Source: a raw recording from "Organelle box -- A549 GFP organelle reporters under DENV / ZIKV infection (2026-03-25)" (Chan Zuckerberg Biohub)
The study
Live A549 human lung adenocarcinoma cells, each well carrying one GFP-tagged organelle marker, were imaged in 3D every 6 h on a spinning-disk confocal in four conditions: two uninfected replicate wells, Dengue virus and Zika virus. With the ACTB marker there are 6 Dengue, 8 Zika and 15 uninfected fields.

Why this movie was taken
It is one uninfected control field, from well B3, for comparison with infected wells; it was not chosen for what it shows and may be uneventful. Left panel: GFP-tagged ACTB, marking the actin cytoskeleton, as a maximum projection that may not span the cells' whole depth, shown with gamma 0.7 and fixed contrast; the brightest parts can saturate. Right panel: label-free phase of the same field, one plane, reconstructed from brightfield. There are only 4 frames, at 0, 6, 12 and 18 h after the first; scale 0.353 µm per pixel. Cells can move, divide or detach unseen between frames. No correction for bleaching, drift or focus was added. No virus or nuclear channel is shown, and fields of one well may overlap.

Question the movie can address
Over 18 h without virus, what happens to the number, shape and position of the cells, and to the level and distribution of the ACTB signal?

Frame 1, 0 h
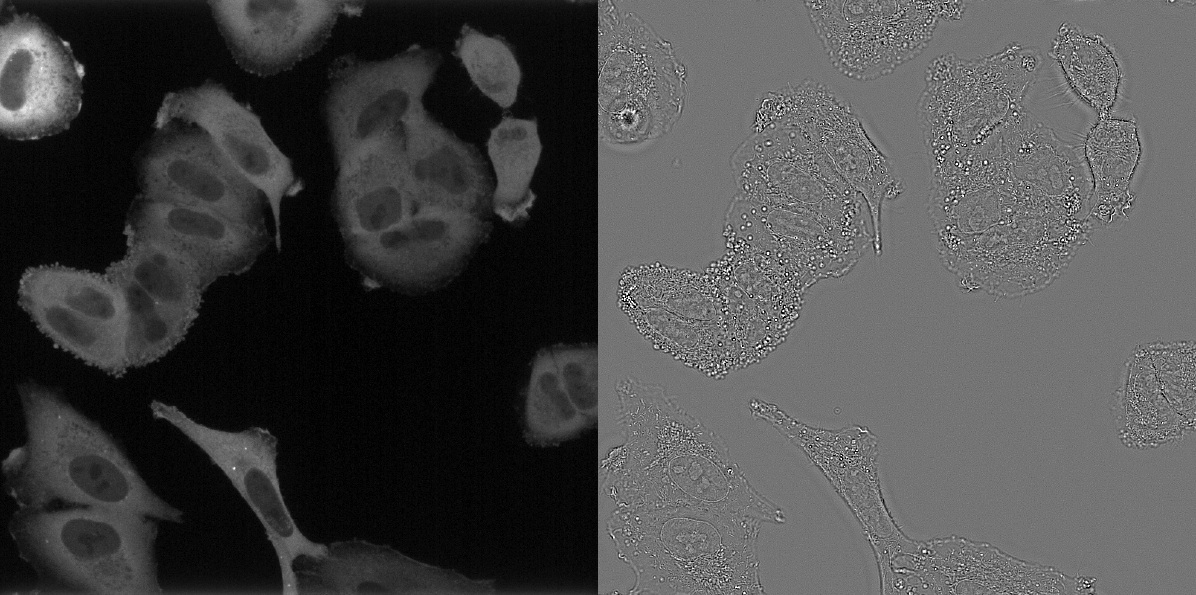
These are A549 cells, a lung adenocarcinoma epithelial line that spreads on the substrate, crawls, divides and holds together in loose islands. Beta-actin drives much of this: monomers (G-actin) in the cytoplasm assemble into filaments that push out lamellipodia and ruffles, support cell contacts and, with myosin, pull in the rear. GFP-ACTB reports both pools, so diffuse signal cannot be read as filaments alone. This uninfected well sets the baseline of growth, motility and actin organisation against which Dengue or Zika effects can be judged.

At the start the culture is sparse, with about twenty nuclei in islands and a few looser cells. ACTB fills the cytoplasm and is weaker in the nuclei, with few clear stress fibres, which suggests a large soluble pool, though the projection may hide fine bundles. Actin is enriched in small ruffles and at some contacts, and knobbly protrusions, either small blebs or short ruffles, fringe the lower end of the left island. The spindly cell below, with its long processes, looks migratory. Two small cells touching end to end beside the right island are possibly recent daughters. One cell at the upper left edge is far brighter, probably from higher expression or greater thickness. Phase shows granules, perhaps lipid droplets or vesicles, and mostly well-spread cells.

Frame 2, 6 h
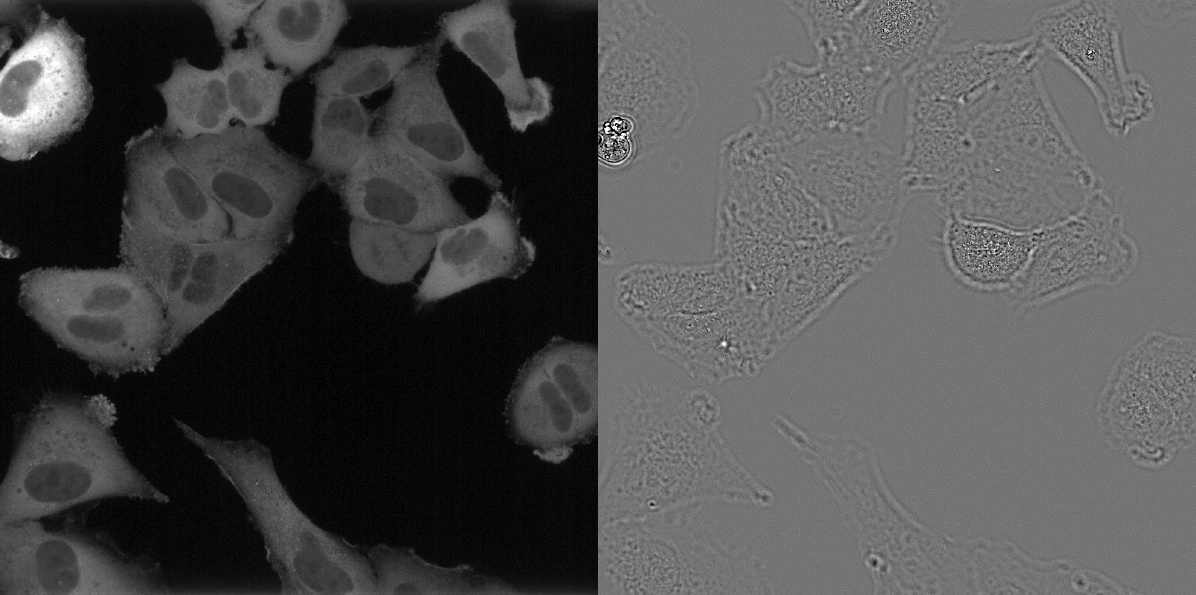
The culture is growing and rearranging: the two islands have met, and one cell is probably dividing. A thin ACTB-containing extension now links the left island's tip to the right island, a first contact rather than a broad junction.

At the lower edge of the right island, a cell has become a smooth dome with strong phase contrast and no clear nucleus. ACTB is excluded only from two faint, roughly parallel bands about 9 µm apart, which fits separating chromosome sets in anaphase, although no furrow shows. In dividing cells generally, a contractile actin cortex and weaker adhesion drive rounding, but neither is resolved here.

The right island has loosened, with gaps between spreading cells. The two small cells beside it seem to have parted, each now with an ACTB-rich ruffle that suggests active protrusion. The left island has a straight lower-right margin, which suggests tension. Above it, two adjacent nuclei share the ACTB level of the single brighter cell that lay there at 0 h, so they are probably its daughters, though a binucleate cell remains possible. A vesicle-filled body, perhaps a dying cell, now lies beside the very bright cell.

Diffuse ACTB is about a fifth brighter, by similar amounts in several cells. A focus shift, which also probably explains the fainter phase granules, could contribute, so this need not mean more actin.

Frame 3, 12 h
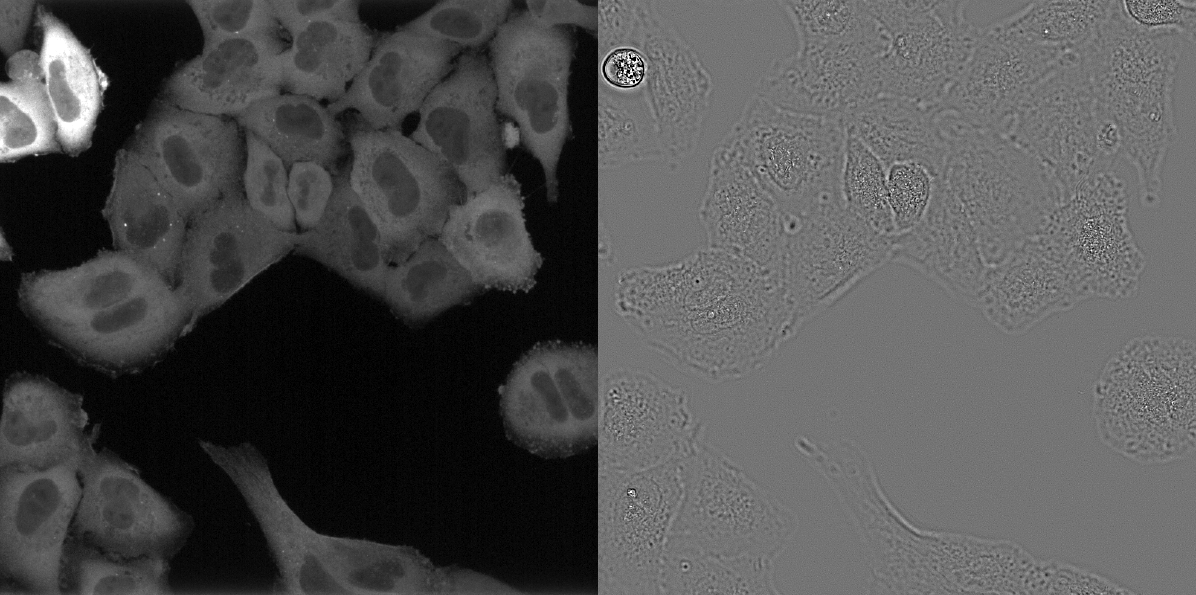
The first contact between the two islands has become a broad, loose epithelial sheet as cells multiplied, spread and made new contacts. Nuclei have risen from roughly 23 to 30 and cell cover from about 44% to 55% of the field, though some cells may have entered from outside. The clearest division product is a pair of small, thick cells at the junction: their narrow, lobed nuclei and strong phase contrast suggest daughters that have not yet fully respread. The domed cell is gone; the flatter cells at its site could be its progeny, but 6 h gaps prevent assigning parents. The group below the left island has also gone from two visible nuclei to four, by division, entry or both.

The very bright cell is now two bright neighbours, probably daughters sharing its ACTB-rich cytoplasm. The isolated cell at the right keeps two close nuclei, but a faint ACTB-poor cleft runs inward between them, so it is probably two tightly apposed cells. The left island's lowest cell shows two nuclei without a clear boundary here and could be either.

A thin ACTB line now rims the straight free margin more distinctly than at 6 h, consistent with a tensed actin bundle. Perinuclear ACTB puncta in one cell are unexplained. The vesicle-filled body beside the bright cells is now a single round one, probably a dying cell or remnant. Overall ACTB brightness is little changed since 6 h.

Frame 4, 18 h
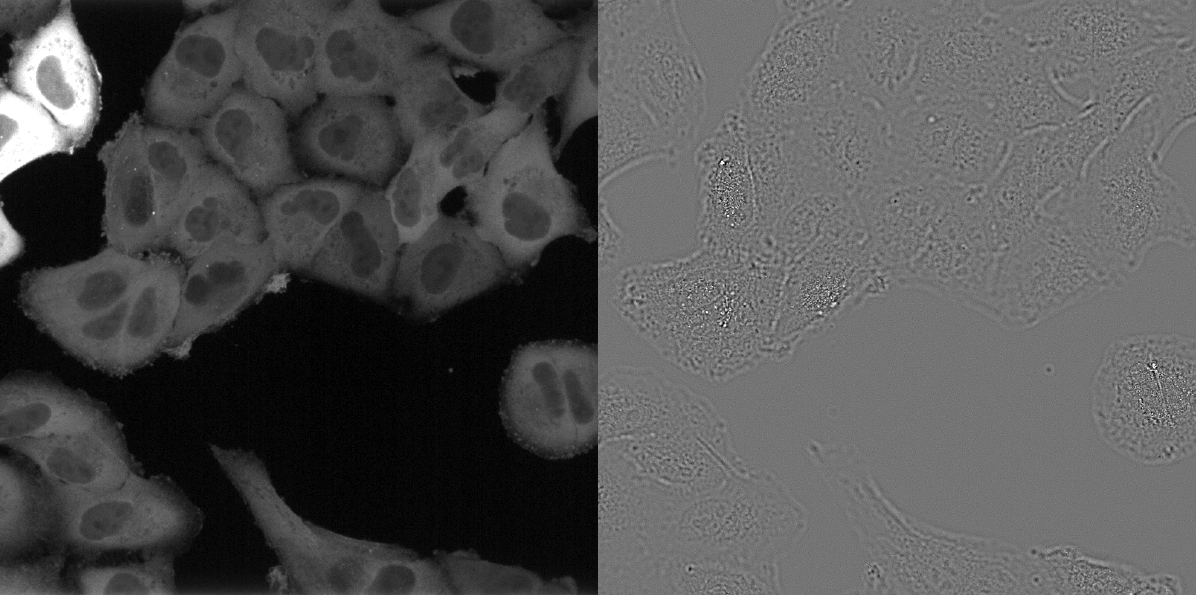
The uninfected cells are packing into a more continuous sheet: gaps in the former junction have narrowed, though holes remain on the right, and cells now cover about 61% of the field. With nuclei in the low thirties, the count has risen little since 12 h and entry from outside could contribute. No cell shows the strong phase contrast of the thick pair at 12 h, so those daughters have probably flattened, although I cannot trace them individually.

The cell along the straight margin has shortened and lost its thin ACTB line. ACTB-rich tufts now mark the ends of that edge, suggesting that a tensed bundle gave way to local ruffling.

The lowest island cell now shows three nuclei separated by faint ACTB-rich bands. Tightly apposed or overlapping cells fit as well as one multinucleate cell. The isolated pair of nuclei has barely moved, and a phase line and a fine ACTB-poor cleft between them again favour two cells pressed together.

ACTB puncta persist in probably the same cell. The vesicle-filled body is gone, its fate unseen. Diffuse ACTB in most cells remains similar; the brightest cells are too saturated to compare.

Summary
A549 epithelial cells divide, crawl and join into a sheet, using actin to push out ruffles, support contacts and bear tension. At 0 h about twenty nuclei lay in sparse islands and looser cells, with ACTB mostly diffuse, lower in nuclei and enriched in edge ruffles. By 6 h the islands had made a first thin contact, the right island had loosened, a domed cell with two bands of ACTB exclusion was probably in anaphase, and the left island had a straight free margin. A vesicle-filled body, probably dying or a remnant, lay beside the bright cell at 6 and 12 h. By 12 h the contact had broadened into a sheet, about thirty nuclei were present, and a thick pair at the junction looked like recent daughters. By 18 h the sheet was more continuous, with nuclei in the low thirties, and the straight margin had lost its thin ACTB line and carried ruffle-like tufts at its ends. The culture therefore grew and cohered, but 6 h gaps hide division, death and the paths between.

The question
The movie answers partly. Across all four frames, nuclei rise from about twenty to the low thirties and cell cover from about 38% to 61% of the field; division probably contributes (6 and 12 h), but entry across the field edges may too. Most cells remain spread. The islands touch by 6 h and merge by 12 h, the spindly cell's tip retracts by about 24 µm over 18 h, and the isolated right-hand pair barely moves. Diffuse ACTB rises by about a fifth between 0 and 6 h, then stays nearly level; focus and bleaching are uncorrected, and the brightest cells saturate, so this is not a measure of actin amount. Its distribution changes locally, at ruffles, contacts and the straight margin. One field gives no rate or variability, and without infected fields says nothing about viral effects.

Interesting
1. Two nuclei stay closely paired in the isolated right-hand unit (0–18 h), and the lowest left-island cell goes from two to three. This could mean failed cytokinesis or tightly apposed cells. An ACTB-poor cleft and phase lines between the isolated nuclei favour two apposed cells there; for the lowest island cell, a phase line (0 h) and ACTB bands (18 h) lean the same way, less surely. Membrane and DNA dyes with fine z-stacks would decide.

2. One very bright cell becomes a bright pair by 12 h, and by 18 h a further bright lobe enters at the edge, either a third cell or part of the pair. High ACTB expression may be inherited through division; moderately likely for the pair, uncertain for the lobe. Frequent imaging with lineage tracking and unsaturated exposure would test this.

3. The straight margin's thin ACTB line, clearest at 12 h, is lost as the cell there shortens and tufts appear (12–18 h). Tension may have been released, or the bundle may have left the projected depth; my confidence is low. Laser cutting, myosin imaging or blebbistatin would test tension.

